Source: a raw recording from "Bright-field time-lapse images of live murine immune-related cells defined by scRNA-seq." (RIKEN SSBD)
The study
The depositors filmed single live mouse cells in bright field, then isolated each with an automated cell picker and assigned its type by single-cell RNA sequencing. One set covers three cell lines (T cell, leukemia, hematopoietic progenitor); the other covers primary peripheral blood mononuclear cells (CD4+ T, CD8+ T and B cells).

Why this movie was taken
It is one of many recordings in a collection linking live-cell images to sequencing-defined type, and was not chosen for any event. It shows one primary CD8+ T cell. No treatment, stimulus or control is recorded; medium, temperature and substrate are unknown. Single greyscale panel, transmitted light, one focal plane, Nikon Ti2-E, 20x objective. There is no reporter: brightness is optical contrast and depends on focus. 30 frames, 1 min apart, 0 to 29 min. The field is 32 x 32 µm, enlarged 4x from 100 x 100 px (0.08 µm per pixel as shown; true sampling 0.32 µm), with fixed contrast and no frames dropped or averaged. The crop appears re-centred on the cell in each frame (inferred), so travel across the dish cannot be read. Any other cell in view is of unknown type.

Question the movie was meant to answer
What do the shape, outline and internal texture of a single CD8+ T cell look like over about half an hour, and do they change?

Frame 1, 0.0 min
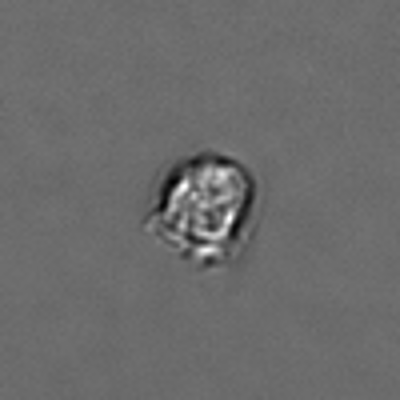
This CD8+ T cell is a small lymphocyte, and it starts the movie polarised: most of its surface is smoothly rounded, while one side carries thin protrusions. In T cells generally, a large nucleus fills most of the volume, and a thin rim of cytoplasm holds the mitochondria, the centrosome and a cortex of actin and myosin under the membrane. Actin polymerisation pushes out lamellae and ruffles, while myosin contraction tightens the cortex, squeezes out blebs or retracts a rear uropod. Circulating cells tend to be round, and chemokine, adhesion or antigen receptor signals can polarise them within minutes.

Here the body is about 7 µm across, as expected for a small, unblasted lymphocyte. Its sharp, continuous edge and mottled interior suggest an intact cell, with the mottling probably coming from condensed chromatin and crowded organelles, which transmitted light cannot separate. On the irregular side, a faint, thin flap and a compact, highly refractile knob extend 1–2 µm beyond the body. These could be a ruffle and a bleb, a uropod tip, or attached debris, and one frame cannot decide. No stimulus is recorded, so the next half hour probes spontaneous behaviour: whether this cortex keeps remodelling, holds its polarity, or rounds up.

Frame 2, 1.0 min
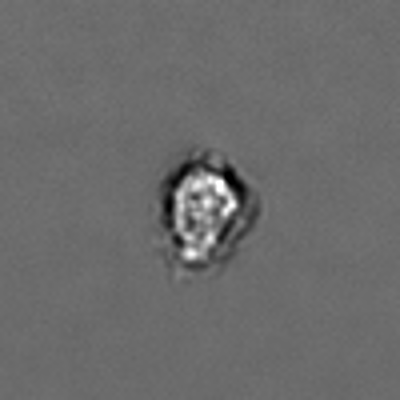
The T cell is advancing on the side that carried the knob. Faint texture fixed in the background slides past it, showing a shift of about 4 µm in one minute, while its nearly round body has become a pear, about 9 µm long and 6.5 µm wide, tapering toward that side. The refractile knob is no longer set apart, and a bright spot now sits inside the tapered end. This favours a cell-derived protrusion over attached debris. Because the taper points the way the cell moves, it is more likely a passing front than a uropod, which trails in migrating T cells, though gentle flow could carry a loosely attached cell the same way.

The first thin flap has gone, while a broader fold now stands about 1 µm off the neighbouring flank and a small, pale bulge has appeared at the opposite, blunt end. Turnover this fast fits actin-driven ruffling, with myosin perhaps pushing out the bulge as a bleb. Rolling could also move a flap from one flank to another. The brighter interior may reflect a thicker optical path or a focus shift, so it does not show that organelles rearranged.

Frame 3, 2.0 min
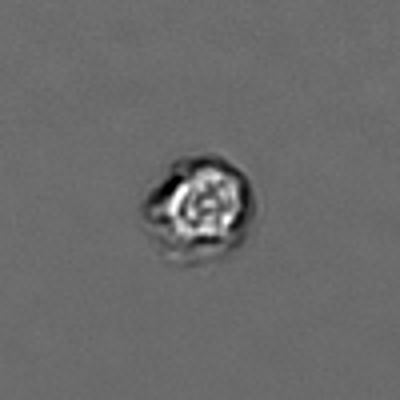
The T cell has moved again, about 6 µm in one minute against the fixed background, veering from the taper's direction toward the adjacent flank, where a blunt wedge now juts about 2 µm ahead. Its body has become nearly round, about 6–7 µm across. The taper and its bright spot are gone, and the body has passed beyond the place where the tip lay, so the taper was absorbed on the move rather than pulled back to a stationary body. A tip that points forward and vanishes within a minute is a passing front, not a uropod. Crawling could do this, but a poorly attached cell could also be partly carried or rolled by flow.

A thin, low-contrast veil curves around the formerly tapered side, 1–2 µm beyond the body. The veil resembles an actin-rich lamella or ruffle too thin to hold the nucleus or many organelles; the wedge is thicker and may contain cytoplasm. The pale bulge at the blunt end is no longer distinct, as expected if it was a short-lived bleb. Protrusive activity still favours the advancing half of the cell, but its form changes each minute.

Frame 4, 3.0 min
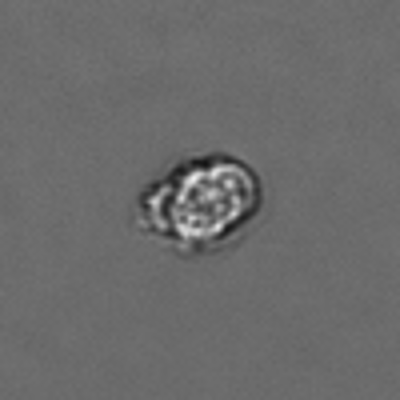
The T cell is creeping toward its wedge, moving about 2 µm that way in the past minute while elongating, with a distinct protrusion at each end. Its body has stretched from nearly round to an oval about 8 µm by 6 µm, and a shallow notch in one flank sets off a smooth, broad bulge at the trailing end. Granular texture continues into the bulge, so it probably contains cytoplasm and organelles rather than being a clear bleb. Local myosin tightening at the notch could squeeze contents that way, although a cell tilting in the focal plane could look similar.

The wedge has stayed on its flank and become a wider, folded lobe reaching 2–3 µm out, separated from the body by a dark crease. Its folded, ragged edge fits actin-driven ruffling. The thin veil has mostly drawn in, leaving a faint rim. The wedge has outlasted the other protrusions and lies on the side toward which the cell is moving, so it is the present front. The crisper interior may simply be focus.

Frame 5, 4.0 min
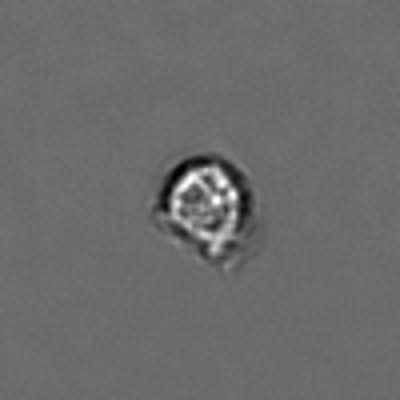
The T cell has drawn up its rear while its front held, contracting into a compact teardrop. Against the fixed background, the outer edge of the folded lobe stayed in place for the minute, while the body moved about 1.3 µm into it and the opposite end, with its bulge, withdrew about 1.5–2 µm. The lobe therefore mostly filled in rather than pulling back, leaving only a thin, low-contrast flap at its margin. Myosin contraction behind a gripped front would produce this.

The body is now about 6–7 µm across and smoothly domed on one side. Between the lobe's remnant and the former bulge, it narrows into a stubby stalk just over 1 µm long, with a faint wisp beyond it. The stalk sits on the side that held the earlier taper and veil, so that side may be prone to repeated protrusion, unless the cell has turned; it could be a ruffle starting or retracting. The smaller outline probably means the cell became taller or tilted rather than losing volume. The sharper internal strand and bright spot cannot be assigned to an organelle, and focus may have shifted.

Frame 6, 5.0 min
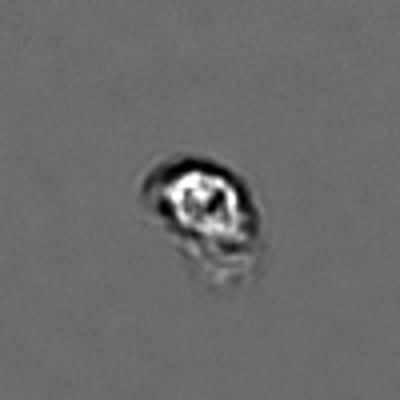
The T cell has put out its broadest thin sheet so far, on the side that carried the stalk a minute ago. The stalk is gone, and a pale, wrinkled fold now spreads about 3 µm beyond the body along much of that flank. It lacks the body's dense granularity, so it is probably an actin-rich lamella or ruffle that excludes the nucleus and most organelles. The stalk may have been an early or folded part of this sheet, though the cell could also have rolled to expose a different face.

The body has spread from a teardrop into a slanted oval, with a small, low-contrast lip at the end toward the old lobe. The cell has moved about 2.4 µm in that direction, roughly at right angles to the sheet, so it is extending two protrusive sites at once and the sheet has not yet led any movement. Repeated extension on the sheet's side hints at a persistent bias in actin assembly. The very dark rim and new dark interior cleft suggest that the cell also tilted or left focus, so the cleft cannot be read as a nuclear fold.

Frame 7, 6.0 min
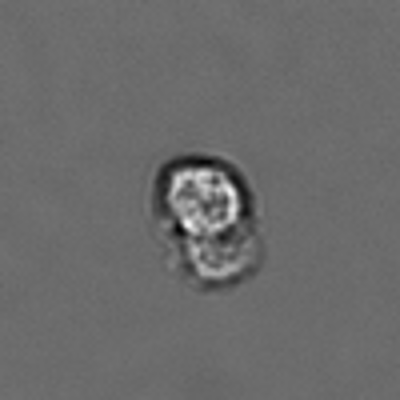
The T cell makes its largest move so far, shifting about 11 µm in one minute, more than its own length, in the direction of the thin sheet. At its leading side, the sheet has given way to a thick, rounded lobe, giving a two-part shape about 11 µm long. The lobe reaches about 4 µm beyond a nearly round main body, with a continuous curved edge and a granular interior, so cytoplasm and perhaps organelles have probably flowed into it. The move could be a burst of fast crawling led by this lobe. It could also mean that the cell lost its grip and was carried: round lymphocytes in two other recordings from this plate move steadily at 7–9 µm/min in much the same direction.

A dark crease and shallow notches mark a waist between the parts. Cortical myosin tightening there could push cytoplasm forward while the bulky nucleus stays in the rounder part, although the nucleus cannot be identified directly. Faint wisps beside the lobe suggest residual ruffling. The waist alone is no evidence of division, and tilt or refocusing could exaggerate the lobe. The dark interior cleft has vanished, so it was probably not a stable nuclear fold.

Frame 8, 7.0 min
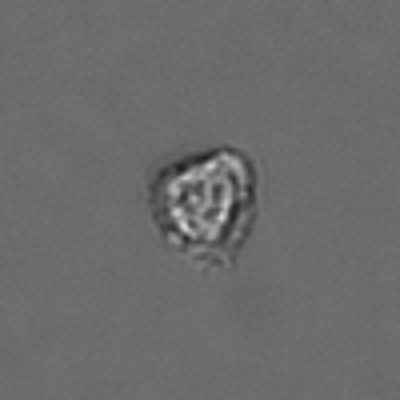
The T cell has moved about another 8 µm in the lobe's direction and lost its two-part shape on the way. Against the fixed background, the body now lies largely beyond the place the lobe occupied, so the lobe was merged into an advancing cell rather than drawn back to a stationary one. Only a pale, curved flap about 2 µm deep stands ahead of it. This further weakens any division reading. The body may have flowed into the lobe as the rear contracted, as in a crawling step, although a loosely held cell carried and rolled by flow could also lose the lobe from view.

The trailing side, smoothly domed for the past three minutes, has flattened and ends in a blunt corner. From there a narrow fold runs down the flank toward the leading flap, set off by a dark crease. The corner may be the last part of the rear to be gathered in, while actin assembly probably supports the fold, so activity has spread beyond the favoured side. The rounded, coarsely mottled compartment inside could be the nucleus with clumped chromatin, but its clearer outline may be only focus.

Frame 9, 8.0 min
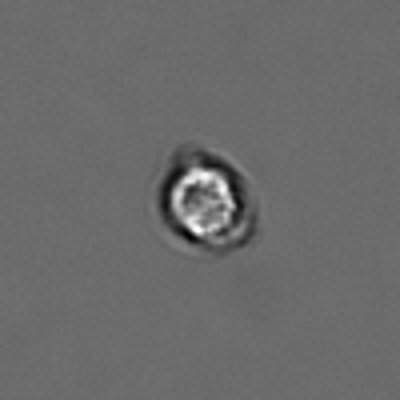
The T cell is rounding up and has nearly stopped, moving only about 1 µm in the past minute after its two long steps. It has gathered in the blunt corner at its rear, while its leading edge has held its place, so the body has settled toward the ragged flap to form a smooth, compact shape about 7–8 µm across. Stronger or more even actin–myosin tension, perhaps with renewed grip below, would produce this. The thicker dark rim and bright inner ring fit a taller, more dome-like cell that bends light more strongly, but a focus shift could give the same contrast and hide thin flaps.

Protrusion has not stopped. The flank fold appears to have shortened into a smooth crescent, a lip about 1–1.5 µm deep next to the old lobe site, probably still supported by actin. A small, low-contrast bump has appeared roughly opposite it, possibly a bleb or a new ruffle, or the former corner if the cell turned. The coarse mottled compartment is no longer sharply outlined, so my tentative nuclear reading gains no support.

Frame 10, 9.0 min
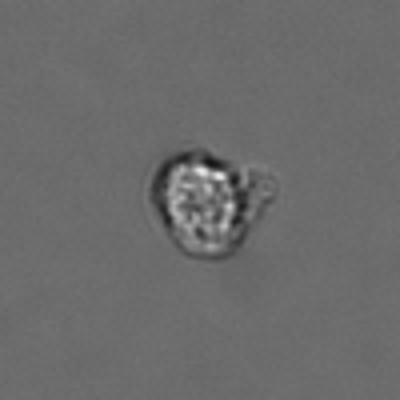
The T cell has ended its brief rounding and is protruding again, sending a thin, ragged flap about 2–3 µm out from the flank beside the crescent lip. The flap is pale and folded and lacks the body's dense granularity, so it is probably a fresh actin-driven ruffle or lamella. A row of dark creases marks its base. The crescent itself has shrunk to a narrow band along the adjoining edge; it may have fed into the flap or been drawn in, and a rolling cell could also bring a hidden fold into profile.

The body has relaxed into an oval about 8.5 by 7 µm, with a smooth, thin-edged blunt end, and the small bump opposite the lip is mostly gone, which suits a short-lived bleb or ruffle. The weaker rim and broken inner ring suggest that cortical tension eased and the cell flattened somewhat, although refocusing could contribute. Rounding was therefore a pause, not a loss of protrusive activity.

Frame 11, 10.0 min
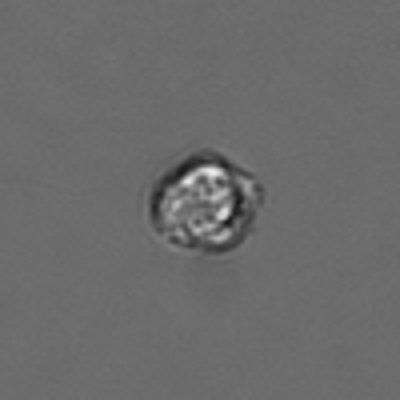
The T cell has moved about 2 µm toward its ragged flap, so the flap was acting as a front. Against the fixed background, the compact, beak-like tip, about 1.5 µm deep, now reaches slightly beyond where the flap's edge stood; the flap shortened mainly because the body caught up with it. The opposite side drew in by a similar amount, as expected if myosin contraction brought up the rear. From the beak's base a smooth, pale band about 1 µm wide curves down the flank to the blunt end, with a dark, arc-shaped crease separating it from the granular body. The flap may have folded into this band, or cytoplasm may have spread into the crescent lip that had narrowed a minute ago.

Roughly opposite the flap, a small, dark-edged crease with a pale pocket has appeared beside the blunt end, which has lost its smooth, thin edge. It may be a new ruffle or a pucker left as the rear shortened. The body is rounder and its rim thicker, suggesting renewed cortical tension, but the simultaneous change in interior texture means focus may contribute, and a slight roll could change which folds are in profile.

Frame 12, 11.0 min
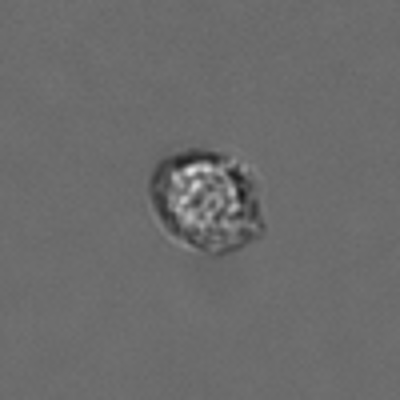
The T cell has redistributed its protrusions without growing much overall, replacing the beak with a pointed corner about 3 µm further along the same flank, toward the blunt end. The corner could be a new actin-driven ruffle, or the old beak carried along the edge by cortical flow or a slight turn of the cell. Only pale fragments and a very faint flap remain near the beak's former site.

The smooth flank band has broken up, and a low-contrast, finely granular apron now fills the blunt end beside the corner. Cytoplasm has probably spread there, beyond the brighter, rounded compartment about 5–6 µm across that may contain the nucleus. The opposite pucker has smoothed away, so it was a short-lived fold unless the cell turned it out of view. The rim is thinner around the apron, which fits local flattening, but the finer texture throughout the interior suggests that focus also shifted.

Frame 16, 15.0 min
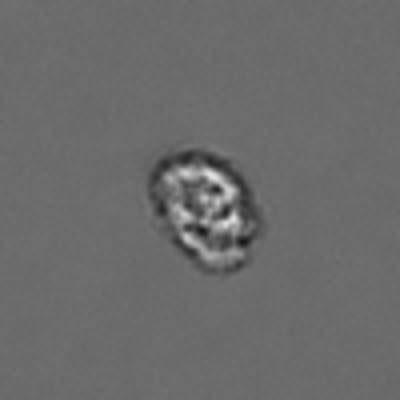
The T cell holds protrusive activity at the apron end for the whole four minutes and creeps that way, covering about 7 µm in four small steps against the fixed background. This is the steadiest polarity so far, with the apron side leading. The pointed corner was gone by 12 minutes, when a smooth crescent fold, set off by a dark crease, swept from the flank round to the apron. The fold became ragged at 13 minutes and narrowed to a flank lip with a small corner at 14, a turnover that fits repeated actin ruffling and retraction at a working front.

Between 14 and 15 minutes the lip mostly disappeared, and the apron became a thicker, rounded end bulge, making the cell about 10 by 7 µm. A dark transverse crease and a side notch now set off this bulge. Cytoplasm probably flowed into it as the cortex tightened behind, while the bulky nucleus may have stayed in the broader, trailing part. A leading bulge is not a uropod, though the earlier leading lobe lasted only a minute or so. The bolder interior contrast suggests that focus or tilt also changed.

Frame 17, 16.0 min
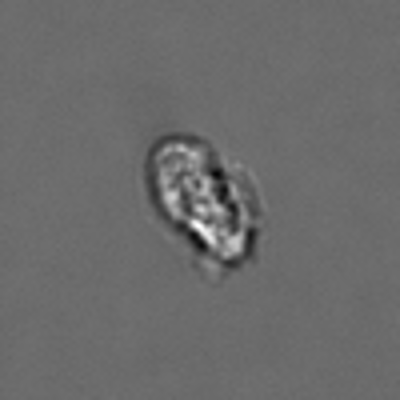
The T cell surges toward its apron end, moving about 7 µm in one minute and stretching to about 11.5 by 6 µm, its most elongated single-body shape so far. The leading edge advanced slightly further than the rear, which accounts for the extra length. The apron's bulge has narrowed into a granular, tapered end, and its transverse crease has gone, so the bulge has merged with the body rather than pinching off. Myosin tightening along the flanks probably narrowed this end and pushed cytoplasm forward; a shallow concavity beside the taper fits that, though tilt could contribute.

A thin, pale flap now stands about 1.5–2 µm off one flank, behind a beaded dark crease, and a faint tuft extends about 1 µm beside the leading tip. Both look like new actin-driven ruffles. The opposite, trailing end is smooth and broad, without a distinct tail, so the cell has a front but no visible uropod. The surge continues the preceding creep, which favours crawling, but it also matches the speed and direction in which round cells on this plate drift, so a partial loss of grip remains possible. The rounded compartment is no longer distinct, so nuclear deformation cannot be judged.

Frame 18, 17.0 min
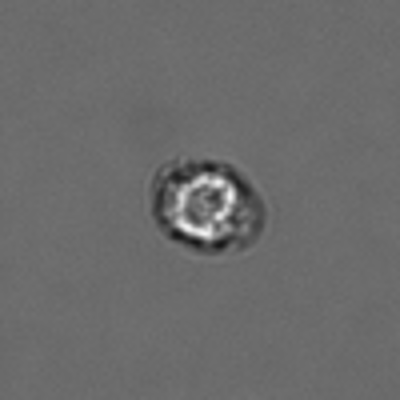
The T cell has lost its front. Within a minute the tapered leading end withdrew about 3 µm, while the broad trailing end stayed almost in place, leaving an oval about 9 by 7 µm. The taper, its tuft and the raised flank flap are no longer distinct. A front that lost its grip on the substrate, or renewed actin–myosin tension pulling it back toward a still-attached rear, would shorten the cell this way, although tilting could foreshorten it. Forward travel has stopped, so the stretched, polarised shape at 16 minutes was short-lived.

Rounding is incomplete: a smooth, low-contrast apron extends about 2 µm beyond the central ring, on the side of the former taper and flap. It probably holds spread cytoplasm, perhaps from the collapsed front. Small folds at the roughly opposite edge suggest ruffling there, or cortex wrinkling as the cell shortened. The bright ring, about 5 µm across, could outline the nucleus, but a taller, lens-like cell or refocusing would also produce it.

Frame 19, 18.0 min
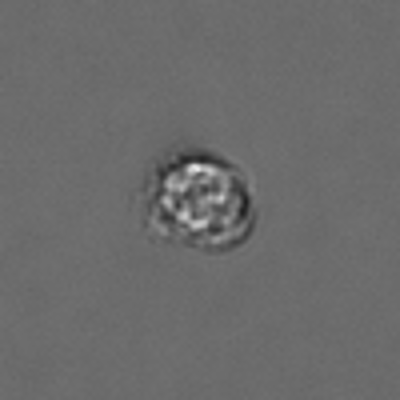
The T cell has reversed direction, moving about 3.5 µm away from its apron and toward the edge that showed small folds a minute ago. There, a pale, ragged flap and fainter wisps now reach 1–1.5 µm out, so thin ruffles have taken over as the leading edge. The former front has become the rear: its apron has drawn in to a smooth crescent fold, roughly 1 µm wide and set off by a dark crease, and the margin on that side has withdrawn about 4 µm. Actin assembly on the new side, with myosin contraction behind, would produce such a switch. The move runs largely against the direction in which round cells on this plate drift, so crawling is more likely than passive carriage, though the cell may also have rolled slightly.

The body is compact, about 7–7.5 µm across, and much of the apron's cytoplasm has probably returned inward. The bright central ring has broken into coarse patches, so it was probably not a stable nuclear outline; a change in focus or cell height could explain both views.

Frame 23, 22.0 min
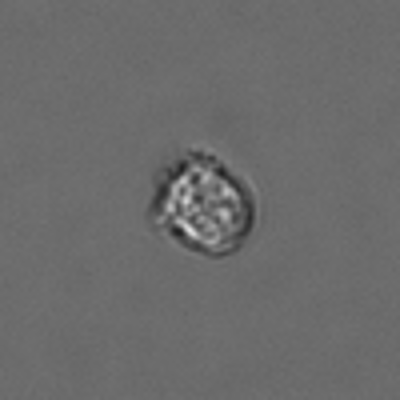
The T cell wavers between its two protrusive sides before moving off again. It hardly travelled by 19 minutes, when the crescent fold had widened into an apron about 2 µm deep beside a compact, rounded body. By 20 minutes it had stretched to about 10 µm, with a narrow fold along one flank projecting past the tapered end as a short spike, and over 19–21 minutes it crept about 2.5 µm, mainly toward that end. The spike was gone at 21 minutes, replaced by a crumpled, granular lobe, while the opposite flank had become ragged.

By 22 minutes the cell has shifted about 2.4 µm away from the lobe, whose margin withdrew about 3 µm, so the old apron side is the rear once more. It now carries only a smooth lip on a body about 9 by 7.5 µm, while small, beaded ruffles stand on the opposite side. Actin assembly probably competes between the two sides, and myosin contraction folds whichever sheet loses and returns its cytoplasm, though rolling could change which folds are in profile. The bright inner ring was clearest at 19 minutes, which again suggests cell height or focus rather than a stable nuclear outline.

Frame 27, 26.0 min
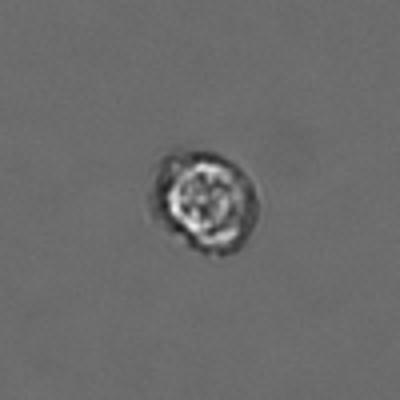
The T cell spends these four minutes compact, never stretching much beyond 9 µm, yet it keeps moving: it creeps about 5 µm away from the former apron side, at roughly 1–2 µm/min, while its cortex sends out short ruffles. At 23 minutes the body rounded up, with low-contrast flaps extending about 1–2 µm on two roughly opposite sides. By 24 minutes it had broadened into an oval with a blunt corner, and most of the flaps had been drawn in or folded. At 25 minutes one side was a smooth dome, while the opposite edge was ragged and flanked by thin skirts. Now those skirts are gone, leaving a rounded body with a smooth margin on the former apron side, which trails, and a small ear on the advancing side.

Fairly even actin–myosin tension probably keeps the body compact while local actin assembly makes each short-lived sheet, though rolling could bring different folds into profile. The ruffles appear on several sides, but the direction of travel hardly changes, so the cell keeps a weak polarity without an elongated shape. The bright inner ring, strong at 23 and 26 minutes but incomplete between, still fits changes in cell height or focus, not nuclear remodelling.

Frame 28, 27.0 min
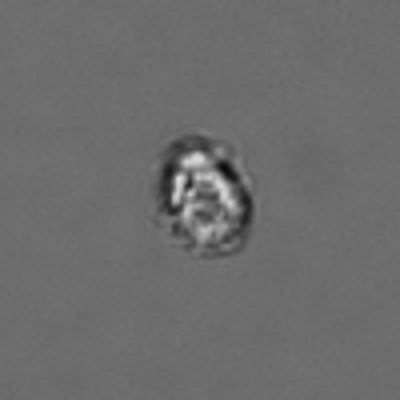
The T cell breaks out of its compact phase, stretching within a minute from a rounded body to an oval about 10 by 7 µm and moving about 2.5 µm toward the side of the small ear. The ear has been replaced there by a smooth, domed cap about 3 µm deep, which now leads. The cap is thick enough to hold bright internal structure, so cytoplasm probably moved into it as the cortex yielded there and myosin tightened elsewhere, though a roll could also bring a bulge into profile.

A very dark crease on one flank, with a thin, pale flap outside it, and a notch with small ragged tags on the other suggest cortical folding and ruffling beside the cap. The trailing margin has also moved up by about 2.5 µm, and its firm edge has thinned to a low-contrast lip, probably locally spread cytoplasm. Extension therefore continues the recent direction of travel, away from the former apron side, and the front has shifted rather than been lost. The inner ring has broken into segments again, as expected if it depends on cell height or focus.

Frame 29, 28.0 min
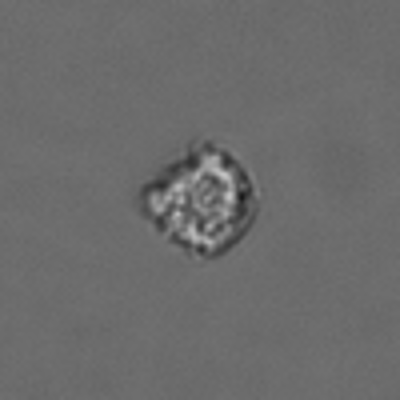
The T cell has swung its front roughly a quarter turn, replacing the domed cap with a blunt, tapered nose on the flank that carried the notch and ragged tags, and it has moved about 2.2 µm toward that nose. Only a small peak about 1 µm high remains at the cap's site, while the nose makes the cell a broad teardrop about 9 µm across. Bright internal material reaches the nose tip, so cytoplasm has probably moved into it as the cortex contracted around the old cap and yielded at the notched flank; a rolling cell could also bring a different bulge into profile. The cap was another short-lived bulge, but each has pointed the way the cell was moving, so a front is being re-formed from minute to minute within a fairly steady course.

Opposite the nose, the trailing margin is a smooth arc with a narrow, low-contrast lip about 1 µm wide, probably thinly spread cytoplasm. The dark flank crease has broken into small spots and the interior shows finer granules around a small ring, which fits a flatter cell or a focus shift and does not identify the nucleus.

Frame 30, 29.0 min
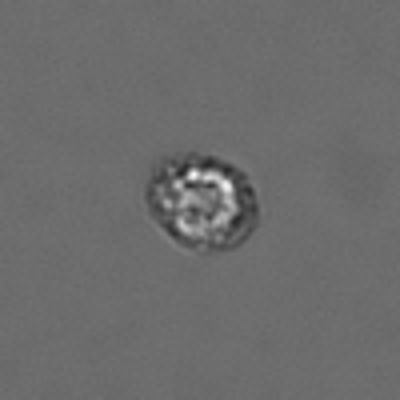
The T cell ends the movie by smoothing into a broad oval about 9 by 7 µm while creeping another 1.5 µm toward the former nose. The margin there has advanced about 1 µm, so the body filled out around the nose rather than pulling it back. The nose has become a rounded, low-contrast shoulder with scattered bright granules, so its cytoplasm has probably spread sideways as cortical tension evened out, though a slight roll could also turn the tip out of profile. On the trailing side, the narrow lip has widened to about 1.5–2 µm outside a dark crease. A faint fringe beside the former nose may be a remaining ruffle.

The incomplete bright ring is back, about 5 µm across, and still fits cell height or focus better than nuclear remodelling. Over half an hour, this cell stayed intact and small, without dividing, and repeatedly remade its outline within a minute or so. Against the fixed background it covered roughly 78 µm and ended about 44 µm from its start, at a median of about 2 µm/min with a few faster bursts. No uropod formed and no single front lasted, but protrusions often faced the way the cell moved, so it probably crawled, at least between the bursts.

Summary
This small CD8+ T cell stayed intact and undivided while repeatedly remaking its surface and changing position. Fixed background texture shows that it covered about 78 µm and ended 44 µm from its start. In T cells generally, actin assembly pushes out thin sheets and cortical myosin draws up the rear or squeezes cytoplasm into bulges. The shape changes and slow travel fit that balance, although neither protein was labelled.

The cell moved toward its first protrusions (0–2 min), then crept into a folded lobe (3–4 min). A wrinkled sheet (5 min) and thick lobe (6 min) faced the direction of two long steps, about 11 and 8 µm (5–7 min). The cell rounded and nearly stopped (8 min), followed a flap (9–10 min) and crept about 7 µm behind an apron (11–15 min). It surged about 7 µm, stretched to 11.5 µm (16 min), then lost that front (17 min) and reversed (18 min). After wavering (19–21 min) it crept away from the old apron side, first compact (22–26 min), then with a cap (27 min) and a nose (28 min), ending as a broad oval (29 min).

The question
Partly answered. Shape and outline clearly change: the cell moves between a compact body about 7–8 µm across (8, 18 min), a two-part form (6 min), a stretched form (16 min) and a broad oval (29 min). Its margin alternates between smooth arcs, ragged flaps (5, 9 min) and folded lips (10, 18 min), often within one minute. Its interior stays mottled but shifts between coarse patches (18 min), fine granules (11, 28 min) and a bright ring (17, 29 min). Whether organelles or chromatin moved is not answered, because focus, cell height and rolling also alter texture. Other CD8+ T cells in the collection range from nearly round to strongly elongated with a distinct knob or tail, so this cell's appearance cannot stand for the type.

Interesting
1. Protrusions often face the way the cell then moves (2, 5, 9, 11–15 min), and at 17–18 min the front collapses and the opposite side takes over. This looks like crawling with weak, switchable polarity. In other T cells, losing microtubules gives a similar unstable uropod and frequent turning (PMC2808253). Confidence is moderate for the link and the reversal, low for the cause. Labelled actin and centrosome on adhesive and non-adhesive surfaces would test it.

2. Travel is uneven: about 2 µm/min at the median, with steps of 7–11 µm/min (5–7, 15–16 min). For comparison, cytotoxic T cells in collagen average about 5 µm/min (PMC7028084). Round cells in two other recordings from this plate drift at 7–9 µm/min in much the same direction as the bursts, so these may be lapses of grip rather than fast crawling; the later movement crosses or opposes that drift. I am confident in the displacements but unsure of their cause. Beads in the medium and imaging every few seconds, with and without myosin inhibition, would separate the two.

3. The bright inner ring comes and goes, often but not only when the cell is compact (8, 17, 19, 23, 26, 29 min). It may report cell height or focus rather than the nucleus: round cells on this plate show it steadily, while two CD8+ T cells from other plates have reversed contrast. Confidence is moderate. Focus stacks with DNA and membrane dyes would decide.

